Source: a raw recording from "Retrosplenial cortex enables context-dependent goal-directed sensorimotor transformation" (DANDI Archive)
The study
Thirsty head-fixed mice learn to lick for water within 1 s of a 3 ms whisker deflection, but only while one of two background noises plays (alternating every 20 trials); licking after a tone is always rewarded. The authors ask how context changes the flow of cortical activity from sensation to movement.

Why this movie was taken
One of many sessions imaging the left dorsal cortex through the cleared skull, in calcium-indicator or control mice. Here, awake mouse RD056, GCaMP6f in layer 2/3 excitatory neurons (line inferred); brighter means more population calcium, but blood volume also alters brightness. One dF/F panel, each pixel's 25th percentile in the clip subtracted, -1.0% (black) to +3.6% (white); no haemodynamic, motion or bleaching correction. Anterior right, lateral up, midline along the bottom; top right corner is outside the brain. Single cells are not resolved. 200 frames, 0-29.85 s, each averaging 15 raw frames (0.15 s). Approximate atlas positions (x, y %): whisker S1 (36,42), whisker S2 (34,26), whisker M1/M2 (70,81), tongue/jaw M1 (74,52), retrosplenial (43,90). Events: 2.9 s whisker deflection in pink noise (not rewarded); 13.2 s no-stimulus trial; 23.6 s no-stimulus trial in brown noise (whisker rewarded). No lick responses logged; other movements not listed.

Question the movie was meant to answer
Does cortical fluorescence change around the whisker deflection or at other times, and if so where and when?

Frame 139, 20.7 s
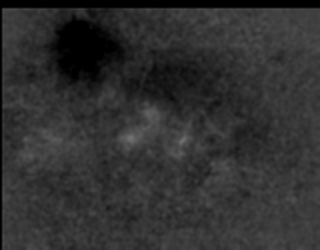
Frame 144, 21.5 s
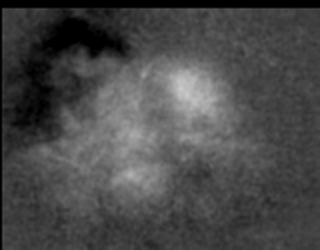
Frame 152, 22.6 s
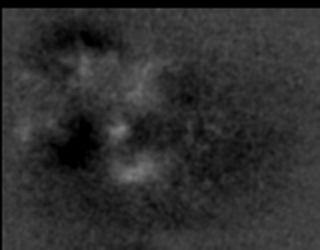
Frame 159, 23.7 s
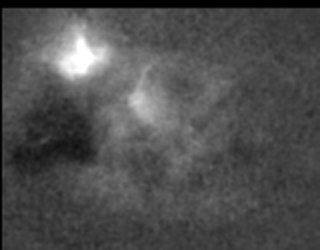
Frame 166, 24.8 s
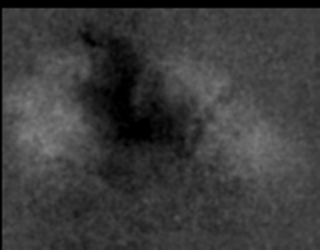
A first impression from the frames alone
Probable auditory cortex goes from a deep trough to a burst above the display scale at nearly the same place. Seen: at 20.7 s a rounded patch reaches the bottom of the scale after only weak local activity. By 21.3-21.5 s it is an irregular crescent whose medial side has refilled. Its lateral core outlasts the activation of nearby S1 (22.1 s) and is still dark at 22.6 s. By 22.9 s a compact focus occupies or adjoins the site; it exceeds the scale by 23.4-23.9 s and fires again at 25.5 s. Known: blood inflow usually follows local activity by about a second, and recovery from inhibition can produce rebound firing. Inference: this could be a local silent state with rebound, which would be unusual in an awake mouse. Blood redistributed from elsewhere or brain displacement could still explain the dark phase, and one sequence cannot show that the trough caused the burst.

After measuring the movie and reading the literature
Auditory cortex dims, then flares
In one awake mouse the hearing area of the cortex suddenly dimmed and flared about two seconds later in nearly the same place, but whether the dimming was silence or blood, and whether it caused the flare, cannot be told from these movies.

Untested first: no blood correction, unclipped data, face video, noise-switch time or spikes were available, so neither the origin of the dimming nor its link to the flare can be proven here.

Seen, in one event in 1 of 6 movies: auditory cortex fell from +0.5 % to below the -1 % display floor between 19.95 and 20.7 s after only weak local activity. The dark patch reached about 3.4 mm2 and spread backwards; S1 also dimmed. A lateral crescent stayed dark until 22.65 s. The area then jumped from 0.1 to 1.9 % in one frame at 22.95 s, peaked above 3.2 %, and fired again at 25.5 s. Movement proxies were flat at trough onset. Averaging, baseline subtraction and clipping cannot create such a sequence, though clipping hides its depth.

The first reader's description holds. Measured by brightness increase, 98-100 % of the flare lies inside the early trough and 20-39 % in what was still dark; even the darkest pixels flared. Yet the core had partly refilled, to +0.2 to +0.5 %, about a second earlier, and deeper pixels did not flare more.

Does a trough predict a flare? At moderate cut-offs, no: 8 of 21 episodes in five GCaMP movies, 8.1 expected. At the strictest, 6 of 12 against 1.9 (p=0.0055), 5 of 11 without the main movie, and not when time is reversed (2 of 12). That is 1 of 12 cut-off pairs, chosen afterwards, and does not survive correction (about 0.07). It counts against my reading and keeps rebound alive at about 15 %.

The trough may be a real loss of ongoing activity: the GFP mouse shows little auditory contrast. But its cortex elsewhere shows equally deep, fairly fast dark patches, and blood-related GFP signals are known to be regionally uneven.

The flare resembles the clip's auditory bursts at 13.5 and 25.5 s (r = 0.91, 0.93), and awake L2/3 auditory cortex is known to burst. The noise changed from pink to brown somewhere between the 2.9 and 23.6 s trials, and the authors report auditory activation within 100 ms of such switches. A gap between noises could explain both phases, but Methods call the noise continuous, and the burst starting at 13.2 s is an equal candidate.

Conclusion: a real sequence, cause undetermined, most likely a quiet phase and an ordinary burst. The switch timestamp and a pre-registered trough-burst test over whole sessions, with GFP mice, would decide.

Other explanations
A. Silent state with rebound burst (the finding): about 15 %, raised from 7 % after checks. For: same pixels by increment, 6 of 12 strict episodes vs 1.9, not in reverse. Against: partial refill 1.6 s before the burst, late depth does not predict a bigger burst (r=+0.13 to +0.26, i.e. less dark pixels rose slightly more), no excess at looser cut-offs, RD055 0 of 3.
B. Noise change with a silent gap (pink stops near 20.5 s, brown starts near 22.8 s) explaining both: about 15-20 %, overlapping with the noise-onset share above. For: a switch must occur in the clip; abrupt auditory-shaped onset. Against: Methods call the noise continuously present; an auditory burst starting at 13.2 s is an equally good switch candidate; burst keeps rising for 0.75 s and recurs at 25.5 s; S1 dims too. One timestamp decides.
C. Blood volume alone for the trough: about 35 %. For: no correction; GFP patches as deep elsewhere; widefield GFP signals vary by region. Against: weak prior activity, little auditory contrast in GFP.
D. Movement or display: about 5-10 %. Clipping hides depth; movement proxies flat at onset, but face movement was not seen.

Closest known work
Nearest: PMC12866753 (opened, targeted passages): awake L2/3 auditory cortex mixes desynchronised activity with population bursts, and it cites intermittent L2/3 shutdowns in sleep; same area and layer, but two-photon, no trough-to-burst claim. What is left as new is only the mesoscale sequence, one event. PMC13313688 (opened): auditory activation at noise switches, same task; averaged, no trough. PMC9722264 (opened, targeted): bursts alternating with silent periods, said to occur locally and in awake rest; its slow-wave recordings are under isoflurane. PMC5444901 (opened, targeted): frequent up/down transitions in quiet awake mice; single-cell patch. PMC12119086 (opened, widefield section): blood-related GFP signals in widefield are sizeable and regional. PMC13725235, PMC8673837 (abstracts only): auditory activations after sound offset.

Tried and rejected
Could processing have produced it? Display clipping hides trough depth and part of the burst peak; subtracting each pixel's 25th percentile sets the zero but cannot make a 0.3 s step; 15-frame averaging blurs onset to 0.15 s; no projection; the 30 s excerpt gives few events. No duplicate frames.
Withdrawn from my first version: 'the flaring spot had already recovered' as proof against rebound. It rested on a level-defined burst core; increments changed it. Also withdrawn: 'no more often than chance' without qualification.
Shuffle results: main 3/6 vs 3.9 within 3 s; pooled cut-offs 12 pairs, 1 below 0.01, two at 0.06-0.09, the rest 0.17-0.81. Strict cut-off at 7 other sites: S2 4/15, S1 2/16, tjS1 6/17, tjM1 4/10, PPC 3/21, ALM 4/11, wM 4/9, none p<0.1. Episodes without a preceding burst: 3 of 5 vs 0.7, p=0.006, but n=5.
Speed as proof of neural origin: weakened by GFP. Dark-area count in a check invalid for four movies (black borders in mask). Tone maps of RD055 and RD052 peaked elsewhere or were dominated by non-auditory activity, so they do not support the tone match; only RD056b does. Literature searches for awake local off-states with rebound gave no match.

